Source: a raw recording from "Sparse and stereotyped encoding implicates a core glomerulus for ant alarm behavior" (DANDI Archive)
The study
The authors image odour-evoked calcium responses across whole antennal lobe volumes in living Ooceraea biroi workers, to ask how alarm pheromones are represented across glomeruli and how alike this is between individuals. Ants received alarm pheromones, general odorants or paraffin oil (negative control).

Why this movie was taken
It is one of many recordings, not chosen for what it shows; this ant (98-104 days into adulthood) and others were also recorded with this and other odours. Olfactory sensory neurons express GCaMP6s (brighter when calcium rises); their axons end in glomeruli. Right antennal lobe; up is lateral, right anterior, though the picture may be rotated or mirrored. The alarm pheromone 4-methyl-3-heptanol (12%) is given from 2.3 to 7.3 s. 40 volumes, about 1.2 s apart, 0-47.18 s; 0.385 µm per pixel. Left: fluorescence, dim planes brightened. Right: largest dF/F among planes against the first two volumes, black 0% or less, white +150%; falls are not shown. Both project 8 planes (35-140 µm deep, 15 µm apart), so depth is lost. Sideways shifts were corrected; depth drift and bleaching were not, and movement can cause speckle, patches or bright edges at right.

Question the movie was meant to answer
Does fluorescence in the antennal lobe change around the odour, and if so where, when and for how long?

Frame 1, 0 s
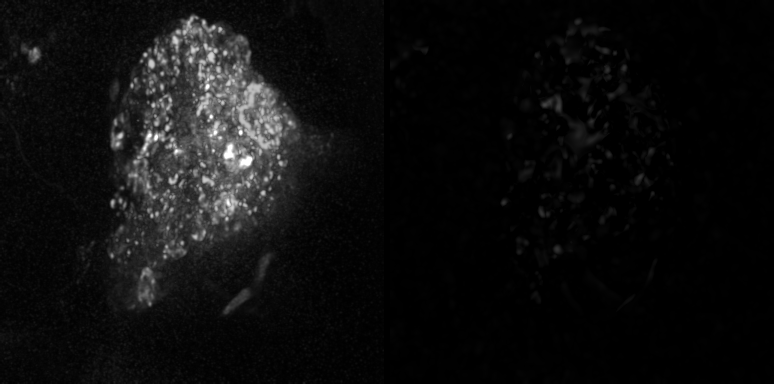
The olfactory sensory neurons are at rest, with about two seconds to go before the alarm pheromone arrives. Their cell bodies lie in the antenna, and what is imaged here is their axon endings in the antennal lobe, packed into glomeruli. From other work, neurons sharing an odorant receptor generally converge on the same glomerulus, and ants have several hundred of them. There the axons excite projection neurons, which carry the signal to higher brain centres, while local neurons adjust it. Only the sensory axons carry GCaMP6s, so any rise reports calcium in the input to the lobe, not its output.

At rest the lobe already glows as a dense mass of bright puncta, probably axon swellings and terminals, with one rounded, bright-rimmed cluster at its edge that may be a single glomerulus. The very bright spots need not be active, since resting brightness also depends on GCaMP6s level and how densely axons pack. The dF/F map holds only faint scattered flecks, with no glomerulus-shaped rise, though this volume is part of its own baseline, so near-zero values are expected.

4-methyl-3-heptanol will test whether few or many glomeruli receive its signal, and how long their calcium stays raised.

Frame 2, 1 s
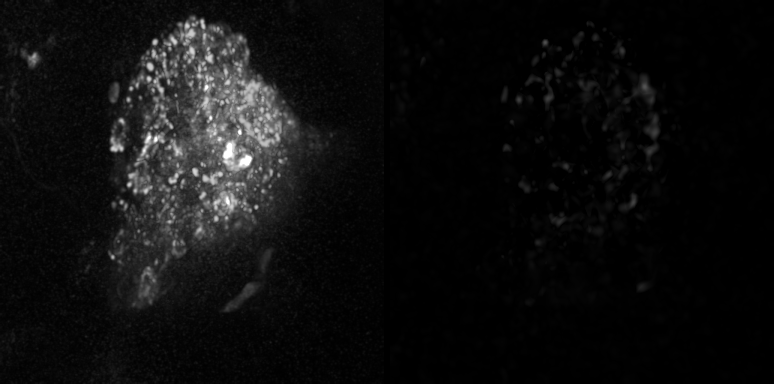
The sensory axons are still at rest, and no glomerulus shows a convincing calcium rise; the odour is due about a second later. What changed is probably the position of the lobe: many puncta have been replaced by differently shaped neighbours, the bright rim of the large cluster has become less distinct, and an oval profile just outside the lobe has strengthened, while the brightest pair of spots stays in place. Calcium can brighten or dim a terminal but would not redraw so many at once, so the brain has probably shifted slightly in depth, perhaps through muscle contraction or haemolymph pumping in the living ant.

The faint dF/F flecks now lie in different places, including along the lobe edge near the rimmed cluster, as expected from such a shift. Because these two volumes form the baseline, a real odour response should fill a glomerulus coherently and persist, rather than outline scattered puncta.

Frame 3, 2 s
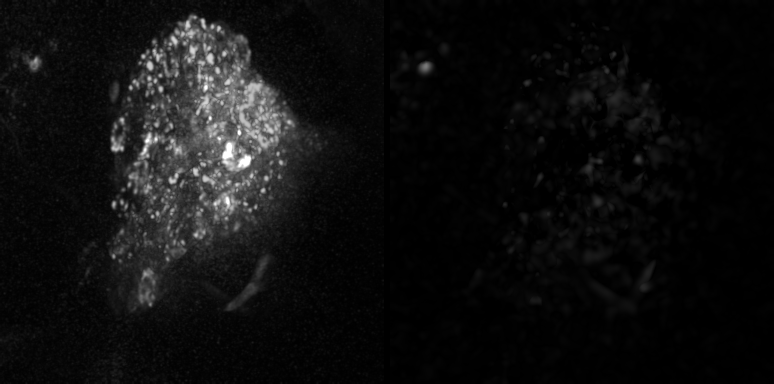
The sensory axons show no odour response yet, and none is expected. The alarm pheromone is only just being switched on around this volume, and it still has to reach the antenna, enter the sensilla and bind receptors before spikes can raise calcium in the axon endings. In closely related work on this ant, delivery itself had a 3 s delay and the first five volumes were taken as baseline [PMC11265976]. The dF/F map has gained a weak, patchy haze over much of the lobe, but it does not fill any one glomerulus. The lobe's fluorescence has not risen overall, and this is the first volume outside the baseline, so the haze is more likely small displacement and noise than sensory input.

The brain still seems to be moving. The oval profile beside the lobe, which had strengthened, has faded again, while an elongated strand outside the lobe now shows a streak of apparent rise. The strongest rise is an isolated spot well outside the lobe, which has moved by about 1.5 µm without brightening, so it is displacement rather than odour-driven input to a glomerulus.

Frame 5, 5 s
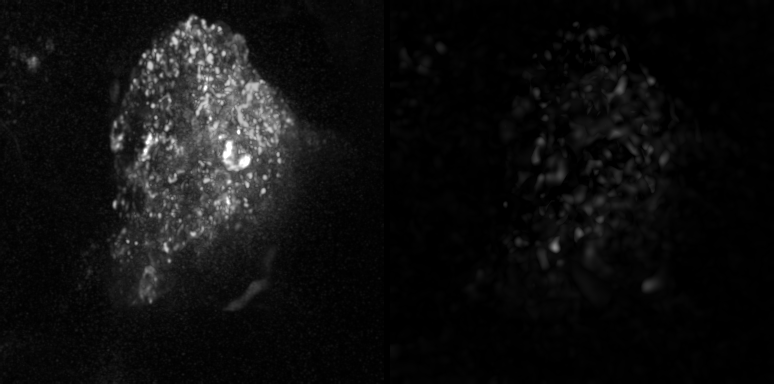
The sensory axons have now had the alarm pheromone switched on for about two and a half seconds, and no glomerulus shows a convincing calcium rise, but with a delivery delay of up to about 3 s [PMC11265976] a response may only now be due. The lobe's dF/F flecks have become more numerous and stronger, yet most are small, scattered and short-lived: two rounded spots toward the anterior side at 4 s are gone by 5 s, when the brightest one lies near the medial end. A few elongated ones along the posterior side last through both volumes without filling a glomerulus. A small new rise of about 25% also appears at the anterior edge, just medial to the rounded cluster; it is one of the few whose timing could suit the odour.

Tissue movement probably explains most of the rest. The strand outside the lobe, which has no reason to answer an odour, changes shape and brightens at one end, while the bright pair of spots is redrawn as a hook. The haze seen at 2 s has grown, but the lobe's fluorescence as a whole has fallen by about 6% since the start. Bright terminals have therefore shifted into formerly dimmer places, rather than the whole lobe gaining calcium. A small response could still be hidden among the flecks.

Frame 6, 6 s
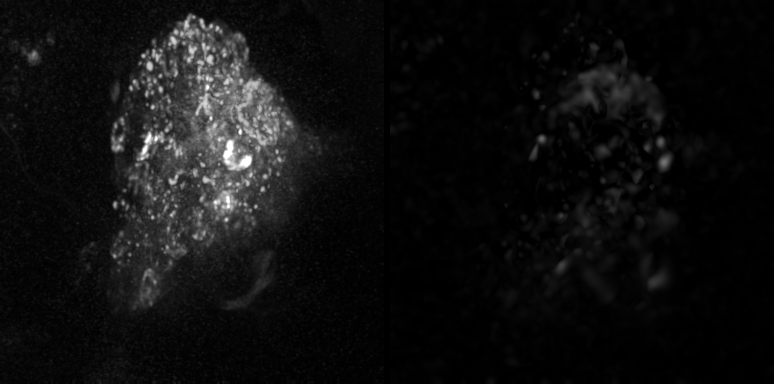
The sensory axons may now be receiving the alarm pheromone at one small site. Two compact dF/F spots stand out at the anterior edge, just medial to the rounded cluster: the medial one has risen from about 25% to 55% in one volume, and a weaker neighbour has reached almost 40%. The odour was switched on almost four seconds ago, but that is not late here. Related work reports a 3 s delivery delay [PMC11265976], and in another ant recorded in the same way with a related alcohol, whole glomeruli begin to rise at this same time. The spots are only about 3-4 µm across, whereas the responding glomeruli in that ant measure about 7-13 µm, so they could be part of a glomerulus cut by the imaging planes, or displaced terminals.

The lateral-anterior part of the lobe also shows a broad, joined-up rise, a faint arch reaching toward the rounded cluster. It is wider than one glomerulus is likely to be, and the brain has clearly moved again: several groups of puncta give way to ring-shaped profiles, and the strand outside the lobe is redrawn as a fainter curve. The arch region as a whole brightens by only a percent or two, so dense neuropil moving into view explains it at least as well as calcium. Persistence in place while the anatomy shifts would favour calcium.

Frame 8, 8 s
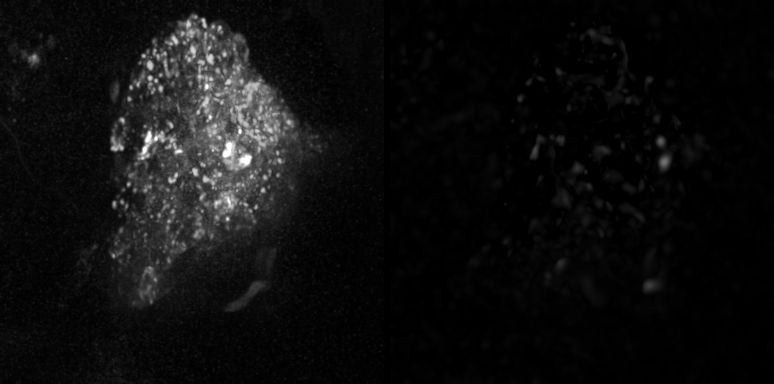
The broad lateral-anterior rise did not hold: it has halved by 7 s, about when the alarm pheromone is shut off, and by 8 s little remains but thin curved flecks. GCaMP6s usually takes a second or more to fade, so brief calcium entry is not excluded. But the strand outside the lobe is redrawn again, its lower segment now brighter, so movement in depth more probably made the arch come and go.

The two compact spots at the anterior edge, just medial to the rounded cluster, behave differently. They keep their places and almost their full strength from 6 to 8 s, near 55-60% for the medial one and 35-40% for the other, while a streak on the posterior side fades by about half. A quick rise followed by a plateau is the course expected of sensory input once the odour has reached the antenna, and responding glomeruli in another ant recorded in the same way do the same. These spots are therefore the best candidates so far. They could still be axon bundles or terminals displaced since baseline. Slow decay now that the odour is off would favour calcium; an unchanging offset would favour displacement.

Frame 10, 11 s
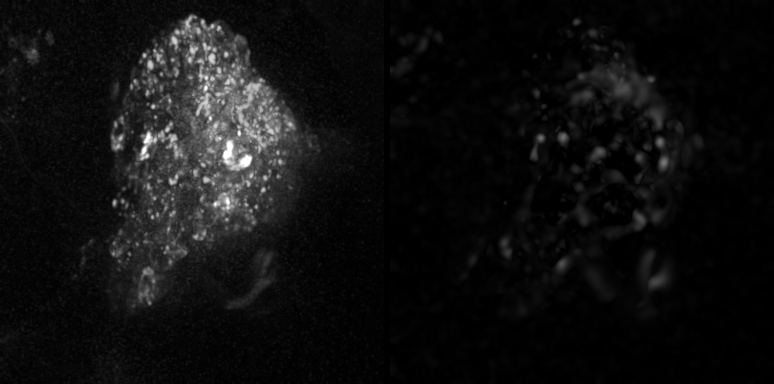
The sensory axons show no new response that fills a glomerulus, although the lobe's dF/F rises strengthen abruptly at 11 s, almost four seconds after the alarm pheromone was shut off. In related work responses are measured about now, between roughly 10 and 16 s of the trial [PMC11265976], so the time alone does not exclude odour input. At 10 s, however, the lateral-anterior arch is absent; one volume later it is back where it stood at 6 s. The strand outside the lobe returns to much the same faint curve as at 6 s, and a cell-like cluster beyond the lobe's posterior edge also rises. The brain has probably moved back to a similar depth, bringing the same tissue into view.

Toward the medial side, a curved rise at 10 s extends into a partial ring around a dark centre. Input to a glomerulus should fill it, so the ring more likely marks displaced borders, though an unseen fall inside is possible.

Of the two anterior-edge spots, the medial one holds at about 55%, unchanged while the arch vanishes and returns around it; the lateral one dips and recovers with the arch. Steadiness does not count against sensory input here, because GCaMP6s signals in responding glomeruli of another ant also stay high for several seconds after odour-off. A fixed offset would look the same.

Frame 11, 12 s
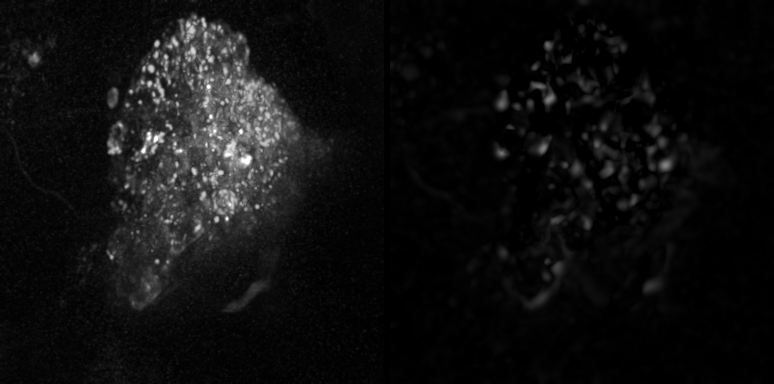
The sensory axons show no new calcium rise tied to the odour. The lateral-anterior arch that returned at 11 s has broken up within one volume into scattered flecks. GCaMP6s usually fades more slowly than that, so the loss fits the brain shifting in depth better than calcium leaving the axon endings.

Structures outside the lobe support this: a long thin fibre, perhaps a neurite or fine trachea, comes into view beyond the posterior side and leaves its own faint dF/F line. An oval profile appears at the posterior edge, and the outside strand's lower segment brightens again, as at 8 s. With planes 15 µm apart, a small movement can bring such thin structures in or out of view.

Of the two anterior-edge spots, the lateral one is weaker, while the medial one is about as strong but has moved by about a micrometre with the tissue. Its survival through a depth shift that redraws its neighbours keeps sustained input possible there. A displaced bright terminal could also survive such a shift.

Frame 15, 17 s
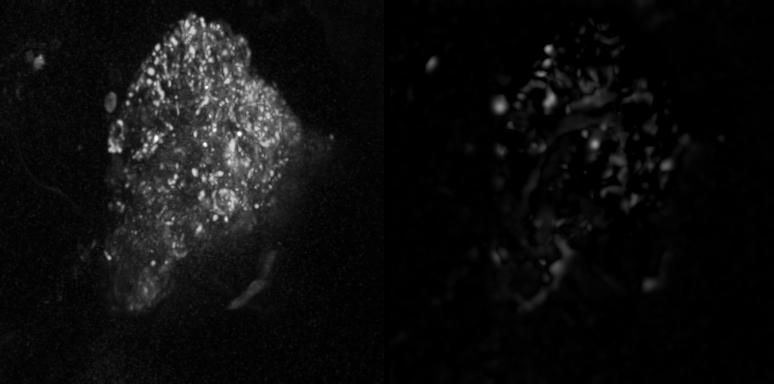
The sensory axons show no new calcium rise that can be tied to the odour, now about ten seconds after the alarm pheromone was shut off. From 12 to 16 s the brain seems to rest near one depth: the puncta keep much the same arrangement, and many dF/F spots hold their places while flickering in strength. At 17 s the anatomy is redrawn, with the bright pair of spots near the centre replaced by a different profile. In the same volume many central and medial spots weaken or vanish, and a thin curved band appears, sweeping from the lateral side toward the posterior edge. A pattern that holds while the tissue is steady and resets when it shifts is best explained by displacement.

A bright spot outside the lobe also shifts and leaves its own rise. The posterior-edge oval stays raised throughout, probably because it moved after baseline.

The two anterior-edge spots now part company. The lateral one varies with neighbouring streaks and is gone at 17 s, so it is a weak candidate. The medial one has sunk unevenly, from about 55% at 11 s to about 25%. A slow fall of this kind suits sensory calcium clearing after the odour, though the depth shift at 17 s accounts for part of it.

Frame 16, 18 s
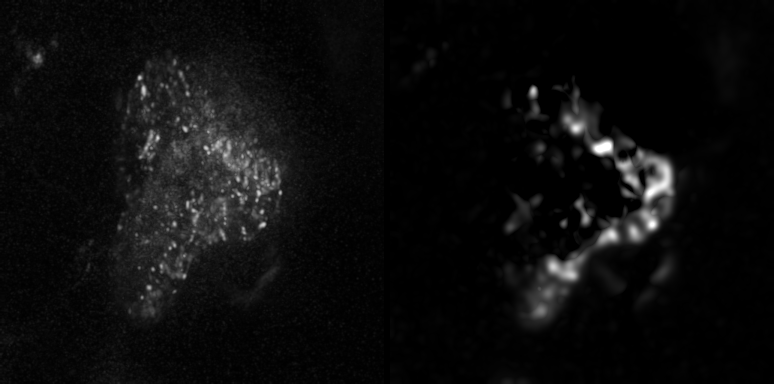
The brain has made its largest movement so far, and the sensory axons still give no interpretable odour response, eleven seconds after the alarm pheromone was shut off. Within one volume the lobe's lateral tip is lost, its anterior corner shifts medially, and most puncta dim or disappear, as does the posterior-edge oval. A spot outside the lobe barely moves, so the tissue probably slid in depth and deformed rather than shifting as a whole. Strong muscle contraction is a likely cause, though I cannot see it.

The intense dF/F band along the anterior and medial margin is what this would produce: bright axon endings now lie where the baseline held dark surroundings. Even the glomerulus-sized ring at the anterior corner follows that displaced border, so it should not be read as calcium entering one glomerulus. The dark interior does not mean unchanged axons, because falls are hidden and fluorescence there has clearly dropped.

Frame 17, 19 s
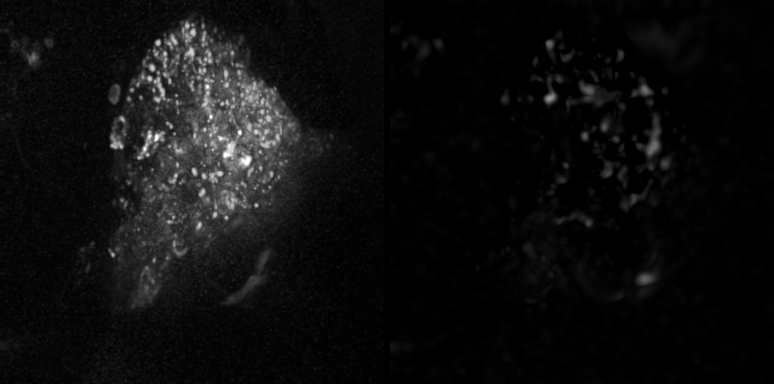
The brain has sprung back close to its earlier position, and with it the sensory axons have lost nearly all of the apparent calcium rise seen one volume ago. The lobe's lateral tip, its dense bright puncta and the bright pair of spots have returned, while the intense band along the anterior and medial margin is gone. Such complete loss within about 1.2 s would be fast for GCaMP6s and coincides with the anatomy returning, so it strengthens the displacement reading. The recovery also shows that the dimming at 18 s was neither bleaching nor damage; a brief, reversible muscle contraction is a plausible cause.

The return is not exact. Two oval profiles now sit at the posterior edge, and the strand outside the lobe is thicker, with its own dF/F spot. The elongated streak left along the anterior edge is therefore probably residual offset. The medial anterior-edge spot comes back in place at about the strength it had before the jerk, between 25 and 30%. That fits sensory calcium still clearing, but twelve seconds after odour-off nothing remaining fills a glomerulus.

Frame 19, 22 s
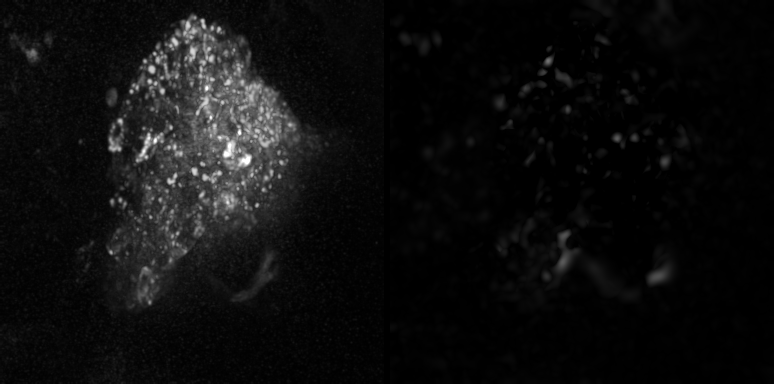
The sensory axons show no new odour-driven input, about fifteen seconds after the alarm pheromone was shut off, while the lobe goes on settling after its large movement. The elongated anterior-edge streak weakens at 21 s and is gone by 22 s, along with most of the central rises. That graded loss could pass for GCaMP6s decay, but the streak appeared with the movement and fades as puncta around it are redrawn, so a shrinking offset is likelier.

The lobe's medial part is probably moving differently. A dF/F rise builds along its anterior-facing border from 21 to 22 s, as rounded profiles, perhaps glomerular borders, become clearer there. A blurred band beyond the border joins it, matching a faint second limb of the outside strand, which suggests displaced tissue. One compact anterior spot survives all three volumes nearly in place, at about 30%. It is the medial anterior-edge spot that rose while the odour was on, now at half its peak; lingering calcium there is possible but unproven.

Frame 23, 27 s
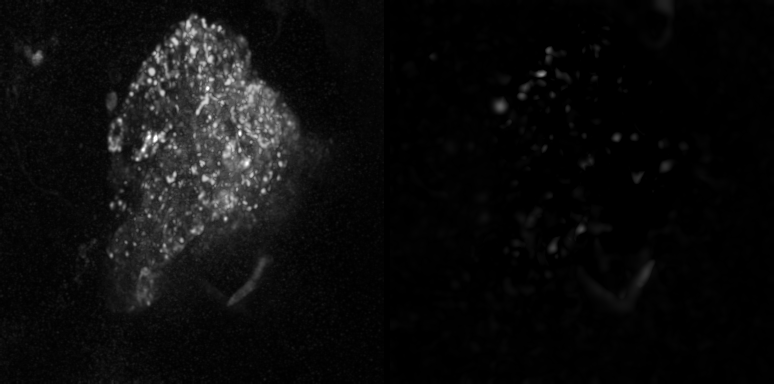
The sensory axons still show no odour-driven rise, about nineteen seconds after the alarm pheromone was shut off, and the brain now appears to move back and forth between two depths. The medial dF/F rise persists at 23 s, nearly vanishes at 24 s, returns at 25 s and is gone again at 27 s. The strand outside the lobe switches with it, thin and straight when the rise is absent, thicker with a brighter lower end when it is present. Steady settling, as I suggested at 22 s, therefore looks wrong. Haemolymph pumping or repeated muscle contraction could drive this, though volumes 1.2 s apart may miss the true rhythm.

The bright central pair, redrawn at 24 s and restored at 25 s, dims markedly at 27 s, so that too is more likely depth than a fall in calcium. A few compact central and anterior spots and the posterior-edge oval remain raised at 27 s. The oval has probably been displaced since baseline; the spots do not fill glomeruli, so sustained input there stays unproven.

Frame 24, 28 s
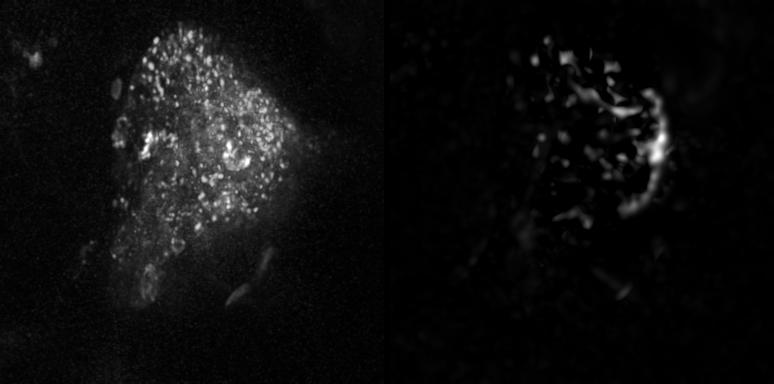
The brain has jerked again, about twenty-one seconds after the alarm pheromone was shut off, and the sensory axons still give no interpretable odour response. An intense dF/F band appears within one volume, wrapping the anterior border around the rounded cluster and running back along the medial side. It is a milder version of the 18 s event: the lobe's lateral part is blunted and dimmer but not lost, puncta are redrawn, and the outside strand now shows as two offset segments. Axon endings have probably been pushed over places that were dimmer at baseline. A late calcium wave would be unlikely to trace one border and reshape the lobe.

The posterior-edge oval supports this, staying visible but shifting laterally as its rise disappears. The medial anterior-edge spot, which had already sunk to about 10% at 27 s, lies beside the new band and can no longer be followed, so this volume says nothing about calcium there. The inner curved band resembles the lateral-anterior arch of 6 and 11 s, so that too probably recurs with movement.

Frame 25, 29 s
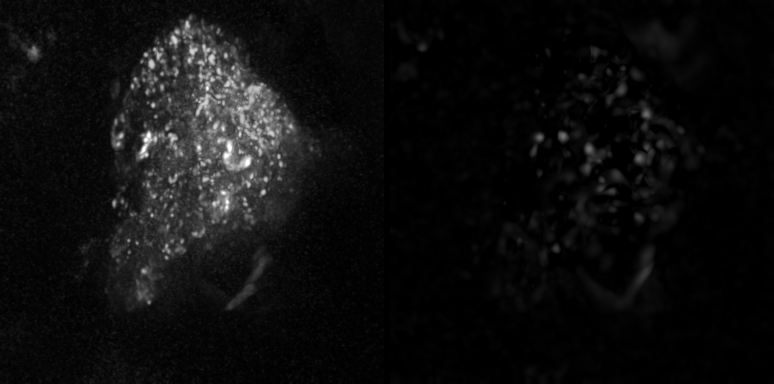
The brain has sprung back again, and the sensory axons have lost the intense apparent rise along the anterior and medial border within one volume, about twenty-two seconds after the alarm pheromone was shut off. The lobe's lateral tip refills with bright puncta as the band vanishes, repeating the 18 to 19 s sequence. Two such reversals make displacement by brief, reversible jerks, probably muscle contraction, more convincing than late calcium entry, which should outlast a volume.

The return is again inexact. A ring-shaped profile at the medial end gives way to a clump of puncta, and the outside strand thickens into one piece, with its dF/F trace bent into a V. Faint haze also rises beyond the lobe's anterior-lateral border, where no glomeruli are visible.

Scattered compact dF/F spots remain. Two on the posterior side were absent at 27 s, appeared with the jerk and are now stronger, at more than 40%. The same pair was raised at 11 s, so a return to a similar depth explains them better than calcium entering a few terminals.

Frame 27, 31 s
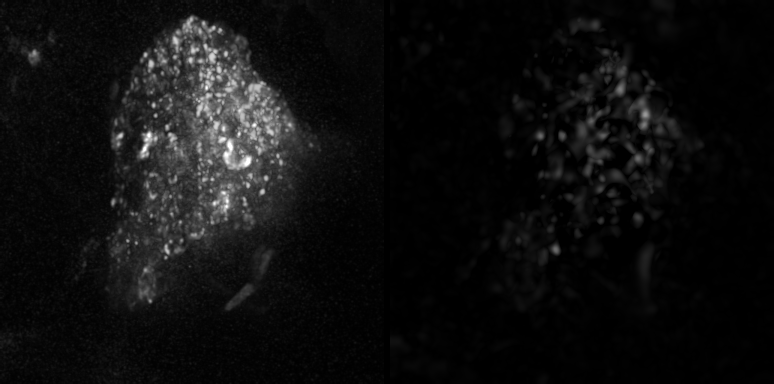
The sensory axons show many more apparent calcium rises, but about twenty-four seconds after the alarm pheromone was shut off these are probably another partial shift in depth rather than late odour input. From 30 s the dF/F spots multiply across the lateral-anterior part of the lobe, and by 31 s they spread through the centre as irregular, partly joined patches. The bright hook hardly changes, so this is much gentler than the jerk at 28 s. Still, the outside strand separates into two offset segments, as it did then, and a ring-shaped profile re-forms at the medial end, while the haze beyond the anterior-lateral border fades.

An elongated rise inside the rounded cluster strengthens at 30 s and holds at 31 s. It lies about 16 µm from the medial anterior-edge spot that rose during the odour, so it is a separate site. Spontaneous calcium entry there is possible, but it came up after the jerk and its neighbours rise with it. Of the two posterior spots, one barely weakens and the other has lost about a third since 29 s, which fits residual displacement as well as fading calcium.

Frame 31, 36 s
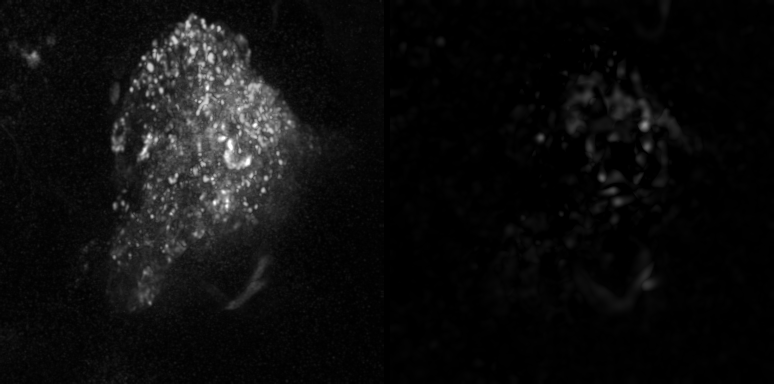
The sensory axons hold an almost fixed pattern of apparent calcium rises from 31 to 35 s, then lose most of it within one volume, about twenty-nine seconds after the alarm pheromone was shut off. The spots strengthen only modestly during the hold, while the puncta keep their arrangement. At 36 s many puncta are redrawn, the posterior-edge ovals return and the smooth lateral-anterior arch reappears, much as at 6 and 11 s. A step in depth explains this better than many glomeruli losing calcium together.

The outside strand joins at 33 s and separates again at 34 s while the lobe's pattern barely changes, so it is a less faithful guide to lobe depth than I have assumed; it probably moves partly independently.

Of the two posterior spots, one fades by 34 s. The other survives the step. So does the compact part of the rise inside the rounded cluster, at nearly its former strength, while its elongated surroundings are lost. Sustained calcium in a few terminals remains possible there, but neither is timed to the odour.

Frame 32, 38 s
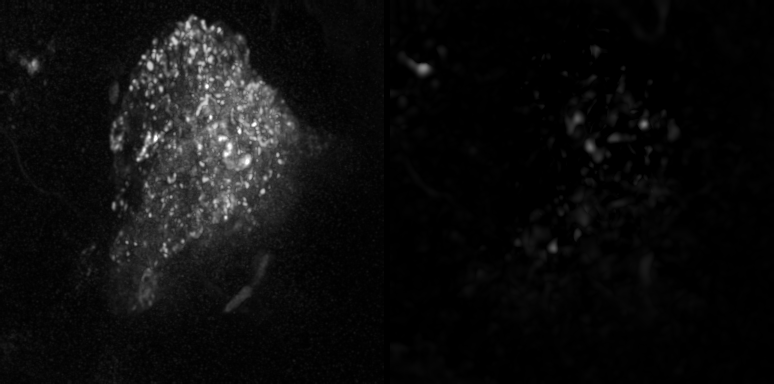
The sensory axons still show no new odour-linked calcium rise, about thirty seconds after the alarm pheromone was shut off, and the brain has shifted in depth again. The smooth lateral-anterior arch is lost within one volume, leaving compact spots and short streaks, while the thin fibre beyond the posterior side comes back into view. The same pairing occurred from 11 to 12 s, so the arch probably depends on which tissue the planes cut rather than on axon activity.

The strongest rise now comes from the cell-like spot outside the lobe. It has moved by about 3.5 µm within one volume while its brightness has hardly changed, so its rise is displacement. The outside strand splits into two offset segments, and a ring-shaped profile becomes clearer at the lobe's medial end.

The surviving posterior spot disappears, which weakens sustained calcium there. The compact spot inside the rounded cluster holds its place but loses about a quarter of its strength. Prolonged calcium in a few terminals remains possible, but an offset since baseline would look much the same.

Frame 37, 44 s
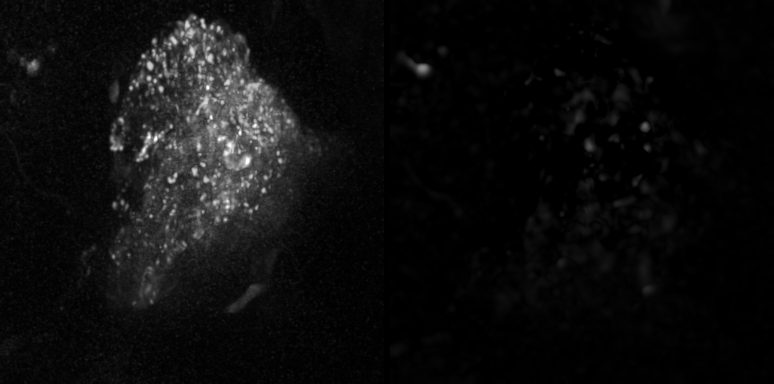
The sensory axons still show no new odour-driven rise, about thirty-six seconds after the alarm pheromone was shut off, and the brain keeps making small depth shifts. The smooth lateral-anterior arch returns as broken patches at 39 s and thins again over the next volumes, while the puncta keep nearly the same arrangement, so little movement is needed to produce it. The outside strand joins a faint second limb in a V at 40 to 41 s, then loses most of its upper part by 44 s.

A posterior spot, probably the one that vanished at 38 s, is back from 39 to 41 s and nearly gone at 42 s. Its return at nearly full strength within one volume suggests that I lost it to depth at 38 s rather than to falling calcium.

The compact spot inside the rounded cluster holds in every volume at 35-40%. Steady calcium in a few terminals remains possible, but the cell-like spot outside the lobe, which is known to have moved, also stays raised in all of them, and lasting displacement could explain both.

